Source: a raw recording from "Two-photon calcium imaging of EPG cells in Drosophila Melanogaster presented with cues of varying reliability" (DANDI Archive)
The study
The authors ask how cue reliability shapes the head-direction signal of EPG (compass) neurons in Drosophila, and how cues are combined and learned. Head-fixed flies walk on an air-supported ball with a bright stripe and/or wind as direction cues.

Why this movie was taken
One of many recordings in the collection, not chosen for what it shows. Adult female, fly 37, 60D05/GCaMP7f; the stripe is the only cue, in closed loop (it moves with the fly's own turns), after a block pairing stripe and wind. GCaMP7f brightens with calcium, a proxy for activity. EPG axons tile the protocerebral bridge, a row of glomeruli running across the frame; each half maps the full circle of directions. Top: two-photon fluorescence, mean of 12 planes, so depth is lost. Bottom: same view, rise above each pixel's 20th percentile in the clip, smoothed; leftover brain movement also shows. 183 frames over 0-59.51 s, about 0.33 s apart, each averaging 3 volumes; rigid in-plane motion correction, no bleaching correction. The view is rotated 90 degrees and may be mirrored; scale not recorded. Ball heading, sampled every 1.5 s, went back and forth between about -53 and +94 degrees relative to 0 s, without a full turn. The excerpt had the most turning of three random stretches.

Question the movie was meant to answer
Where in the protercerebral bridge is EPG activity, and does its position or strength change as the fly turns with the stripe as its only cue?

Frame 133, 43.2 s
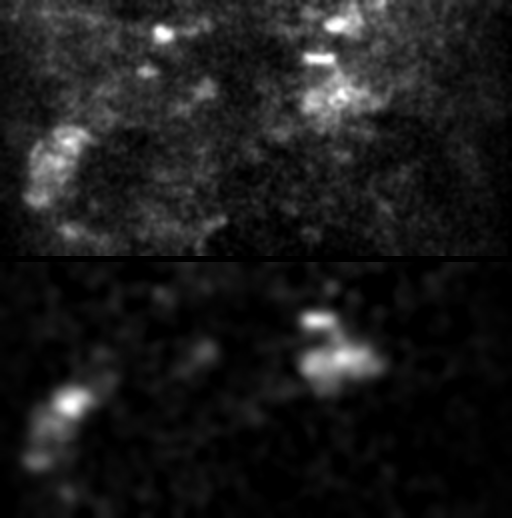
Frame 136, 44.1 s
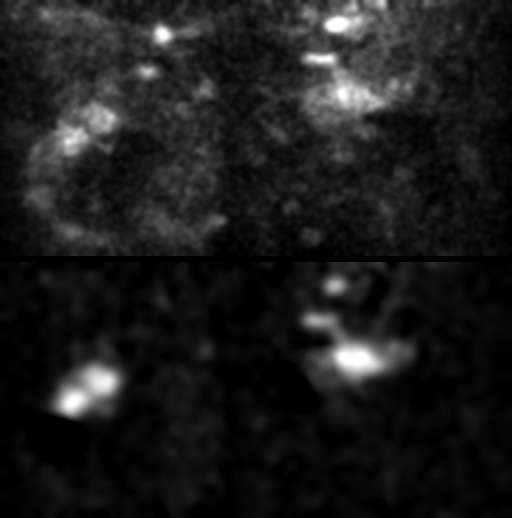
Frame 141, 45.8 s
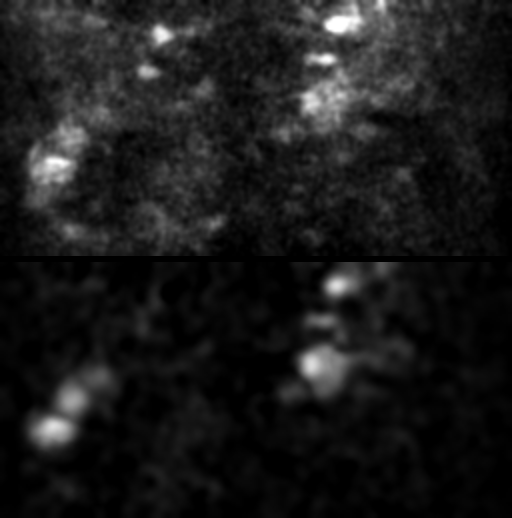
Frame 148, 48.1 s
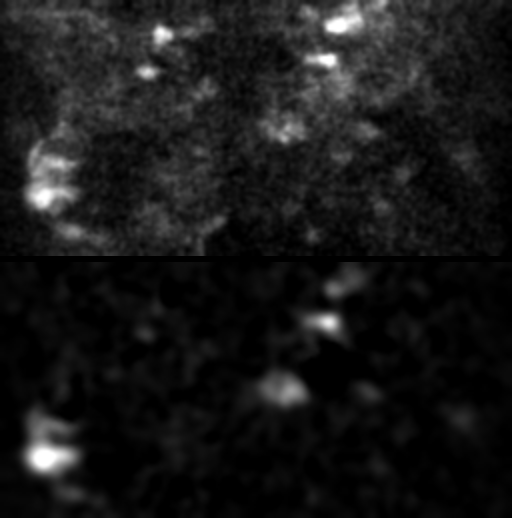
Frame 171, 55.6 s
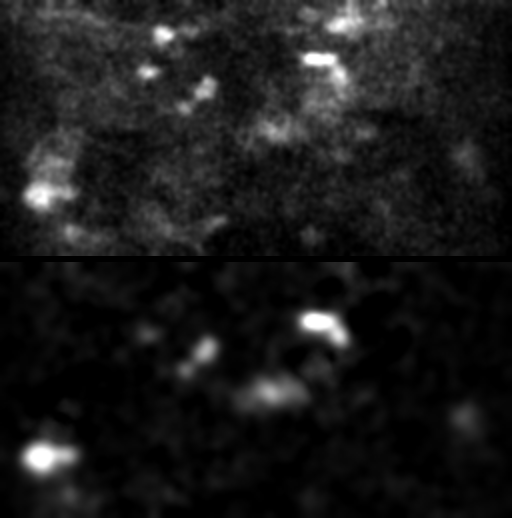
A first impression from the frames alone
Slow, state-like signal that outlasts the compass bump and is brightest when the nearest glomerulus is silent. Seen: at 28.8-37.3 s the spot is small, round and modest. From about 38.9 s it becomes a bar, and by 49.0 s it is very bright with a hook running down toward the bridge. It stays saturated through the slips at 51-55 s and through the bump's departure at 55.9 s, and is still raised, though dimmer, at 59.5 s. The hook points at the intermediate glomerulus, yet the spot is brightest while that glomerulus lies below its baseline. Known: cell bodies and primary neurites often show slower calcium than axon terminals. Inference: this could be an EPG soma or neurite integrating how long the bump has dwelt at one heading, a different 60D05 cell with a slow signal, or a structure rotating or drifting into the imaged depth. The shape change makes depth drift a serious rival. A signal carrying dwell time would be separate from the bump itself.

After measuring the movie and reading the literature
Off-bridge spot is a slow compass-signal echo
In one fly, in two of two recordings, a hooked spot beside the compass structure brightened when the compass signal reached one heading and faded over roughly one and a half to four seconds after it left, as a cell body or stalk of a compass neuron might do, although the cell was not identified.

What is missing comes first. Single planes, a calcium-insensitive marker and single-cell labels were not available, so the spot's identity and the cause of its slowness are untested. A held-out prediction inside this clip was weak (R2 0.30 for the bar, negative for several other pairs).

EPG neurons form a moving bump of calcium in the protocerebral bridge. Above one bridge half sits a spot with a hook that brightens late and outlasts the bump. This is seen: in 3 of 3 R1 departures, two here and one in the same fly's other trial, the glomerulus fell much further than the spot. It is not a lasting state. By 48 s only 35% of the left half's first rise remained, and it is raised at the end because the bump has returned.

The dim glomerulus under the hook is not its match. The spot follows medial right R1 (r 0.83). L4, on the other side, is a poorer guide: only 3 of 7 L4 departures came with a strongly raised left half.

A leaky copy of R1 with a 2 s time constant gives R2 0.94, against 0.69 without leak and at most 0.79 for shifted controls. Dropping clipped frames lowers this to 0.75, still above 0.48 without leak. Glomeruli predict each other with 0-0.5 s in these two trials.

The strongest support is the other trial. The same shape flashes once in the minute, at the bump's single full visit to those glomeruli, then decays with tau 1.4-1.7 s against 0.6-0.8 s in the glomeruli. Time constants carried across trials help in 21 of 24 comparisons, 8 of 8 for R1; the three failures use L4 or R2. Fitted constants also differ between trials.

Could processing have made it? The mean of 12 planes hides depth and merges overlapping structures; 3-volume averaging limits time to 0.33 s; clipping flattens the plateau; the excerpt was chosen for turning. None predicts a lag locked to one heading in two trials, but depth movement is not fully excluded: some reference patches changed brightness, though none shifted over 0.25 px.

Generality is not shown. By a fixed test 1 of 4 other flies has such spots (3 of 4 spots); 0 of 19 pass in the rest.

The likeliest reading is a cell body or primary neurite with ordinary slow calcium. In the passages found, the source paper does not discuss it. Nearest is stimulus-outlasting calcium in fly Kenyon cell somata (PMC5960692); what is left is one heading-tuned example in one fly.

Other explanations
(1) Depth drift: about 5%. Test needed: single planes; cannot be run.
- Against: four reference patches move 0.25 px or less across epochs; in the other trial there is one transient locked to one bump visit; spots at (205,88) and (463,157) co-vary with the left half (r 0.88, 0.82).
- For: patch correlation falls to 0.93 in the worst case and one bright patch drops from 156 to 137-146.

(2) A different heading-tuned 60D05 cell type: about 15-20%. Test needed: single-cell label; cannot be run.
- For: off-bridge slowness passed the test in 2 of 5 flies only, so it is not shown to be a general EPG property; the hook points at a glomerulus it does not follow.
- Against: timing follows specific glomeruli in 2 of 2 trials.

(3) Dwell memory separate from the bump: about 5%.
- Against: a visit of about 1 s sufficed (L4 FWHM 3 frames); perfect integration explains 0.05 in the other trial and 0.76 here against 0.94 for a leak.

(4) A slow non-neural or general trend: about 2%. A time ramp gives 0.63 here but 0.02 in the other trial.

(5) Bleaching, display scaling, repeated frames: under 1%.

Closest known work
Nearest: PMC5960692 (opened, passages). Drosophila olfactory system: odour calcium outlasts the stimulus, and prolonged responses are more frequent in Kenyon cell somata than dendrites. Same: stimulus-specific fly somatic calcium outlasting its drive. Differs: cell type, and odour rather than heading. Left as new: one heading-tuned example beside the bridge, with a time constant, in one fly.
- PMC6664352 (opened, passages): mammalian review; slower somatic calcium decay than proximal dendrite because of volume. Differs: cortex, tens of milliseconds.
- PMC5440168 (opened, passages): R60D05 labels E-PG; slow indicator decay noted. No E-PG soma kinetics in the passages read.
- PMC6283239 (opened, passages): anatomy; does not identify the hook.
- PMC4407839: could not be opened.

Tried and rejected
- Latch or steady accumulation: perfect integral and ramp.
- In-plane drift.
- Held-out within the clip: weak to negative, kept as evidence against.
- Generality: fixed test (R2 at least 0.8, tau at least 1 s, gain at least 0.1 over no leak, above shifted controls). Other flies: 3 of 23 spots passed, all in rec_15982012; 0 of 8, 0 of 4, 0 of 7 in 15981951, 15981985, 15981999. The spots were picked by eye and the best of 9-13 glomeruli was used.
- Same-fly trial, same test: 5 of 8 regions pass (bar left, bar right, hook, midline spot, one bright upper-left cell); 3 fail on R2, 0.71-0.72.
- Earlier wording "clear in one fly, weaker in three" is replaced by these counts.
- First script failed on an import.

